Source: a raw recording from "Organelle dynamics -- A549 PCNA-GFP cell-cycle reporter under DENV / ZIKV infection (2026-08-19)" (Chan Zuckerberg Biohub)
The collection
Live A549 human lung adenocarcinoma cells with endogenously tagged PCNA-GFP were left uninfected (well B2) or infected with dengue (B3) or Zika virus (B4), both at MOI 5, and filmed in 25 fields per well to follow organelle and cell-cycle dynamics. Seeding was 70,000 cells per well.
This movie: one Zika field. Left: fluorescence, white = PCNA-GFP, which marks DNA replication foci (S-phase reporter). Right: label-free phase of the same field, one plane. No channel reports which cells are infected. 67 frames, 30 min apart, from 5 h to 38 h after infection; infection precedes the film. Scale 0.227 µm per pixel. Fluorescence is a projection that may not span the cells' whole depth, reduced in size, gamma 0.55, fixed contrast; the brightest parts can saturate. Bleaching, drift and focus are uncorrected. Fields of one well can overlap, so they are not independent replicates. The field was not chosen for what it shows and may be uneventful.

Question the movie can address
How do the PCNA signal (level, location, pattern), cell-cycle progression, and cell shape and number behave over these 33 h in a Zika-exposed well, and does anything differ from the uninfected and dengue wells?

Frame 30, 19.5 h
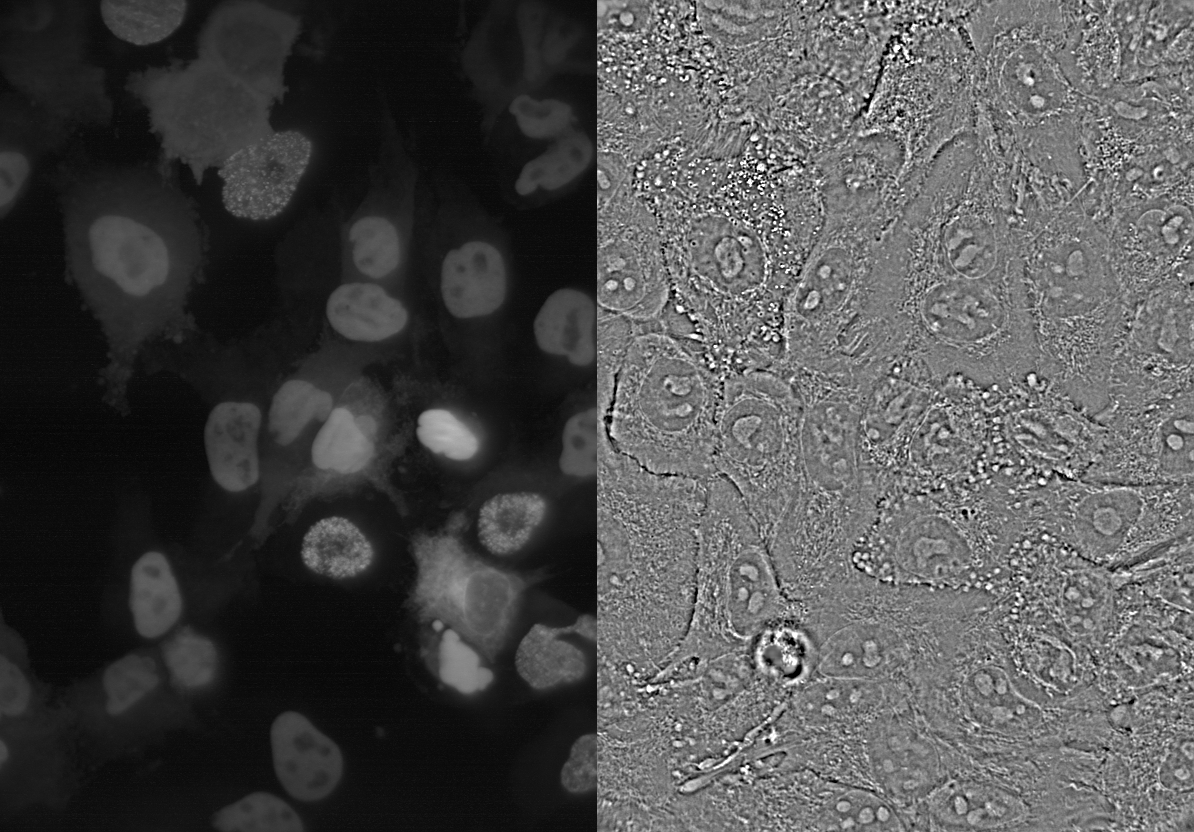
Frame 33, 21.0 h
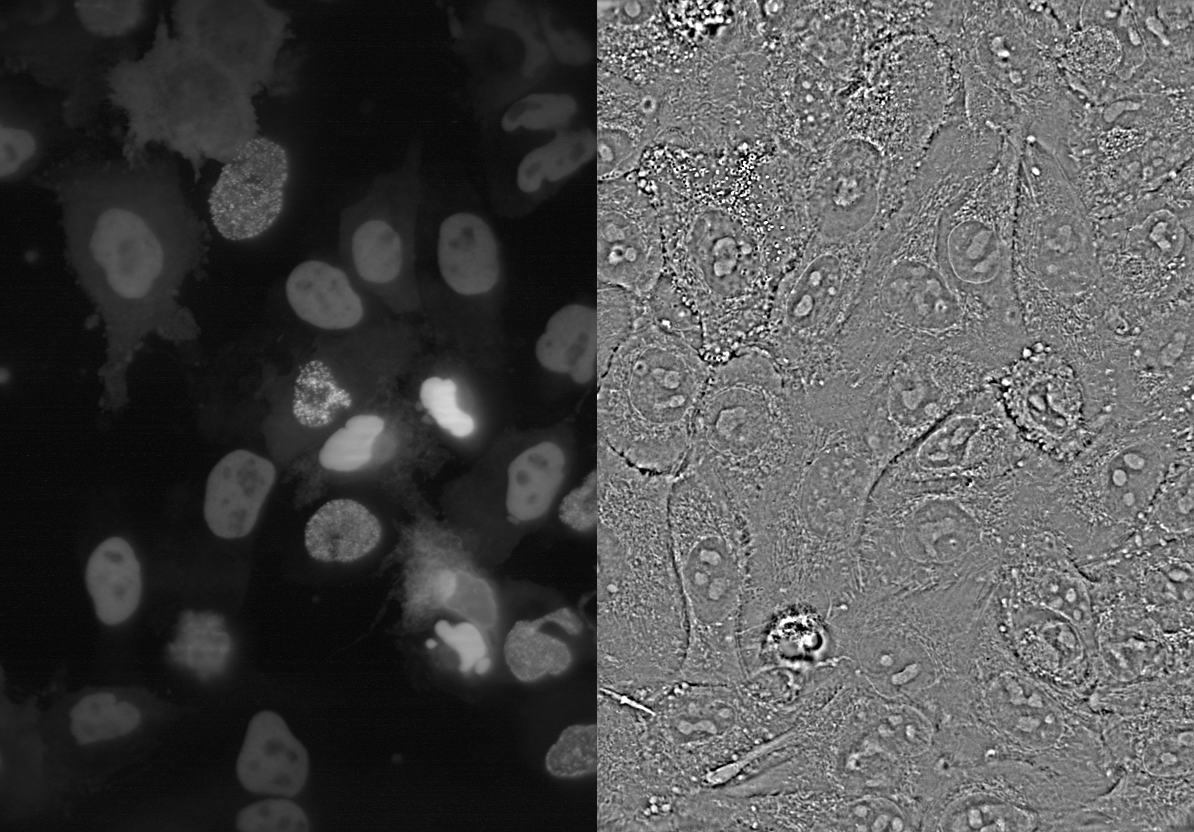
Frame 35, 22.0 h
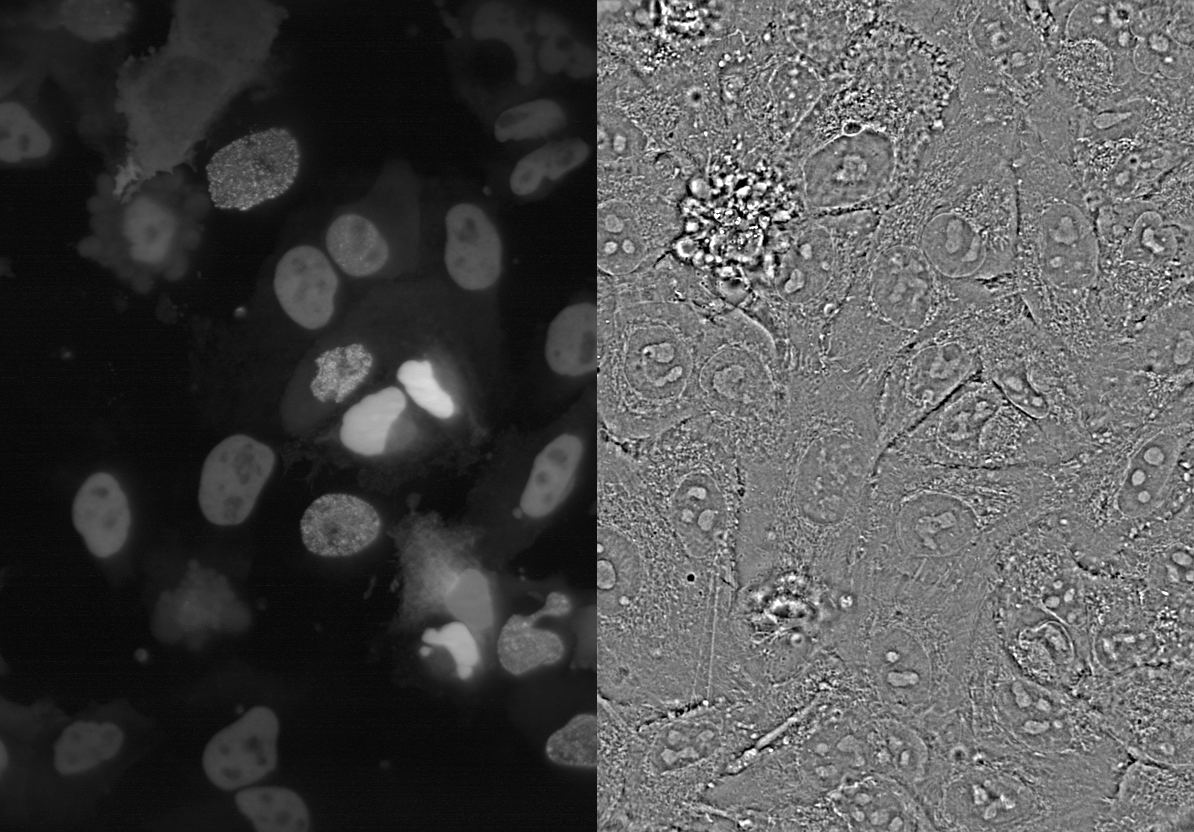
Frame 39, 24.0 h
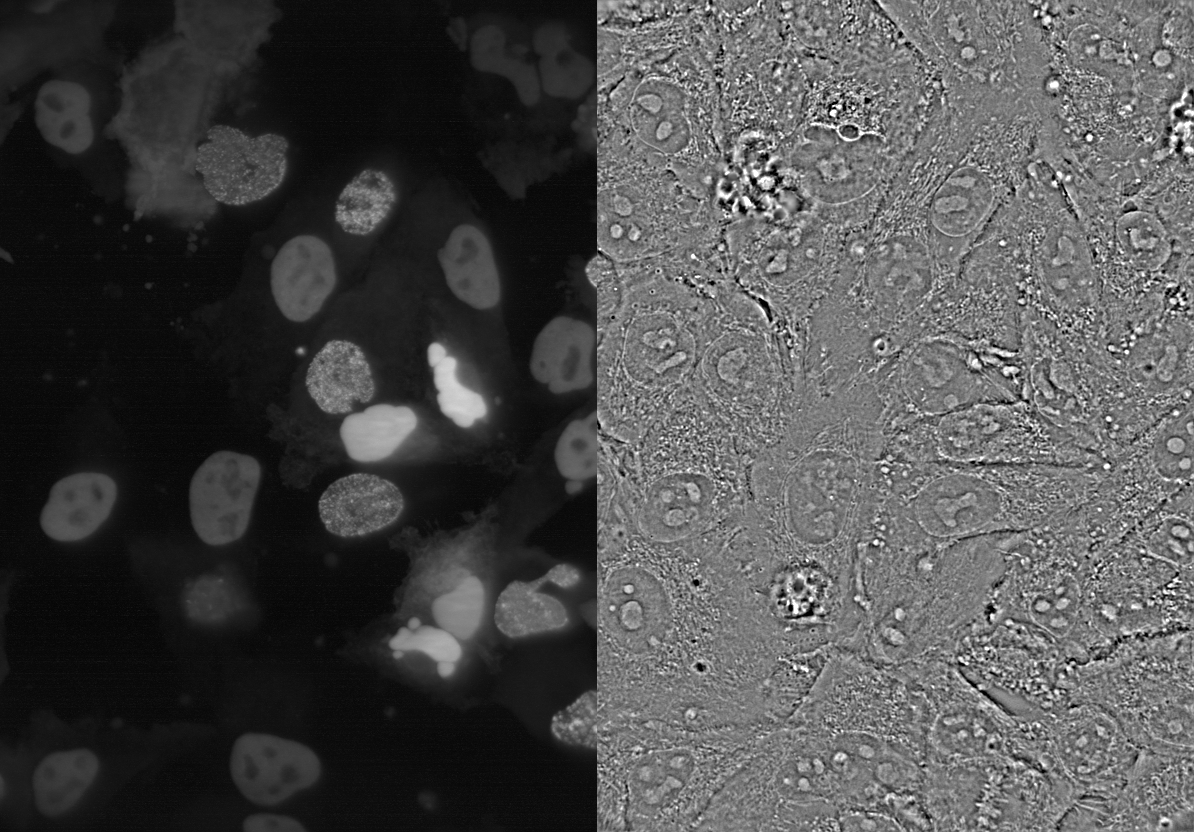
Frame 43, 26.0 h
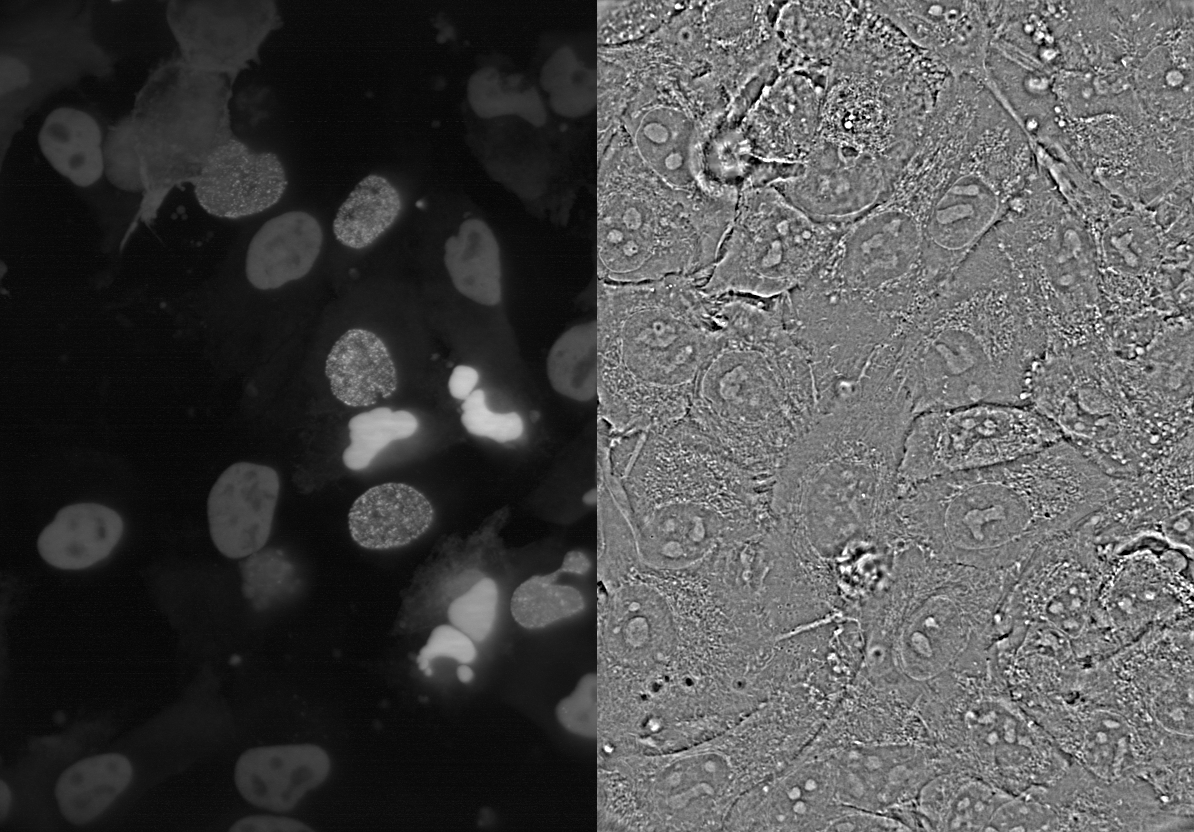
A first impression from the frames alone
Late-born daughters re-form nuclei but do not refill them with PCNA, and most then die. Frames: daughters born at 8 to 17.5 h had nuclei brighter than cytoplasm within about an hour. The 18.5 h sisters showed nuclei with nucleoli in phase, yet PCNA stayed as bright or brighter outside for about 8.5 h, until both blebbed at 27 to 27.5 h. The 28 h sisters stayed diffuse and died near 33 and 34.5 h. At 38 h one 36 h daughter is blebbed and the other is still diffuse. Established: free PCNA normally returns to the nucleus soon after envelope reassembly, and Zika has been reported to deplete some nucleoporins (PMC7354628). Inference: import or nuclear retention fails after mitosis in these cells. A leaky envelope, or a dying state that started before mitosis, would look the same. Interphase neighbours keep nuclear PCNA, so the defect may show only when a cell must rebuild its pores.

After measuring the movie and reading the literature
Some Zika-well daughter cells never refill nuclei with PCNA
In Zika-exposed wells 4 of 13 hand-picked cell divisions gave daughters whose nuclei did not regain the replication protein PCNA before cells began to die, against none of 7 uninfected and dengue-well divisions, a gap too small to rule out chance and with infection and cause untested.

The tests that would show a Zika-caused import defect (infection marker, import reporter, full blinded count) could not be run, and the count that could be made, 4 of 13 scored Zika-well pairs against 0 of 7 uninfected or dengue pairs, is compatible with chance (p about 0.15, by hand; pairs chosen by eye). What follows is a description of a few cells.

When a cell divides, PCNA spreads through it and normally returns to each daughter nucleus. In the sisters born at 18.5 h this did not happen. The lower one's nuclear region stays at 0.84-0.96 of the cytoplasm from 0.5 to 5 h, and by eye no bright nucleus forms until blebbing at 27-28 h. Earlier pairs in the same movie reach 2-3 within 1-1.5 h. The 28 h pair also stays diffuse and dies, but glare affects its ratios (1.22, 1.15, 0.94) and it overlaps slow uninfected cells until 3.5 h. The 36 h pair is filmed for only 2.5 h and cannot be scored.

Slow refilling is ordinary: an uninfected sister sits at 1.0 until 1.5 h, reaches 1.5 only at 5 h, and enters S phase. If the highest ratio near each point is used instead of the hand-placed one, the 18.5 h sister and this uninfected sister match up to 3.5 h and part only at 5 h. B4_0068 has two more non-refilling pairs followed by death, and one at 0.70 that later refilled and lived; B4_0138 has none.

Neither link in the reader's chain is strict. A main-movie pair born at 18 h refilled within about an hour. A B4_0138 pair refilled at once and died within hours.

Could the movie format produce this? The projection may miss a nucleus that lies high, and cytoplasm above and below compresses ratios; unlabelled cells underneath make the phase nucleus of the 18.5 h pair approximate. Bright neighbouring nuclei argue against focus or bleaching as the whole cause.

Cause is untested. A stressed or dying state that includes poor PCNA return is the economical account (about 45%), the slow normal tail next (25%), a specific pore-rebuilding defect about 15%. The nearest opened paper shows Zika moving FOXG1-GFP out of A549 nuclei; another reports Zika lowering TPR, Nup153 and Nup98. New, if it holds, would be the link to division and to PCNA. The archive's lineage tracks could give the missing count.

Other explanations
1. Tail of the normal slow-refilling class, with deaths coincidental (about 25%). For: 0/7 against 4/13 is compatible with chance; two of the four failing pairs overlap slow uninfected cells by at least one measure up to +3.5 h. Against: the uninfected sister rises to 1.5 by +5 h, the 18.5 h sister is 0.87.
2. Infection impairs pore rebuilding or import at mitotic exit (about 15%). For: nuclei below cytoplasm suit a sealed envelope with poor import; Zika lowers TPR, Nup153 and Nup98 by 24 h (PMC7354628). Against: no viral or import reporter; several late Zika-well divisions refill in about 0.5-4 h; 3 of 3 dengue pairs reach about 1.45 or more by 1-1.5 h, although that paper also reports nucleoporin loss with dengue.
3. Projection or placement artefact (about 10%). The projection may miss a nucleus lying high in a daughter that overlaps other cells; cytoplasm above and below compresses every ratio; unlabelled cells lie underneath. Against: neighbouring nuclei are bright in the same frames and a slow class is followed to refilling with the same method.
4. Leaky or ruptured envelope (about 5%): expected near 1 rather than 0.84-0.87, but projection could blur this.

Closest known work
Nearest: PMC9287670 (opened at passages). Zika displaces FOXG1-GFP from nucleus to cytoplasm in A549 at day 1, and endogenous FOXG1 in neural progenitors; SOX1/2 unaffected, and Usutu and chikungunya had no such effect. Same: Zika, A549, a nuclear protein found in the cytoplasm. What is left as new: PCNA, live imaging, and a link to the hours after division; that link rests on 4 pairs.
PMC7354628 (opened at passages): dengue and Zika reduce several nucleoporins, with envelope changes. Possible mechanism; no PCNA or post-mitotic refilling in the passages read.
PMC13561880 (opened at passages): losing Nup62, or blocking Ran, at mitotic exit impairs import and gives smaller daughter nuclei. No virus; Nup62 is not reduced by Zika in PMC7354628.
PMC5464964 (opened at passages): endogenous PCNA reporter; PCNA spreads at envelope breakdown and nuclear level stays low for 8-10 h after mitosis. No slow refilling seen in the passages read.
PMC5180086 (abstract start only): Zika causes abnormal mitosis and apoptosis in neural progenitors.
PMC11379398 (abstract start only): failed nuclear reassembly triggers apoptosis in Drosophila.
PMC3501000 and PMC5069676 (abstract start only): cytosolic PCNA in neutrophils and leukaemia cells through nuclear export.

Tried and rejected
Automatic detection of mitotic discs mixed dead cells and nuclei with true mitoses, so divisions were taken by eye from contact sheets, unblinded and not exhaustive. The first N/C pass had misplaced points (for example the frame 17 pair) and was partly repeated; B4_0068 frame 33 was not. In bright growing nuclei late values fall because the annulus lands inside the nucleus (B2_0007 frame 24: 2.58, 1.58, 1.33; B2_0007 frame 7 upper sister 1.08 at +7 h; B4_0068 frame 21 0.96 at +7 h, where refilling is judged by eye), so low late values there are not exclusion and the method is biased low. Rejected: 'all late-born daughters fail' (18 h pair); 'refilling protects' (B4_0138 frame 35). A diffuse bright cell entering the main field at frame 51 shows replication foci from about frame 59 and is alive at frame 67; its division was not seen.

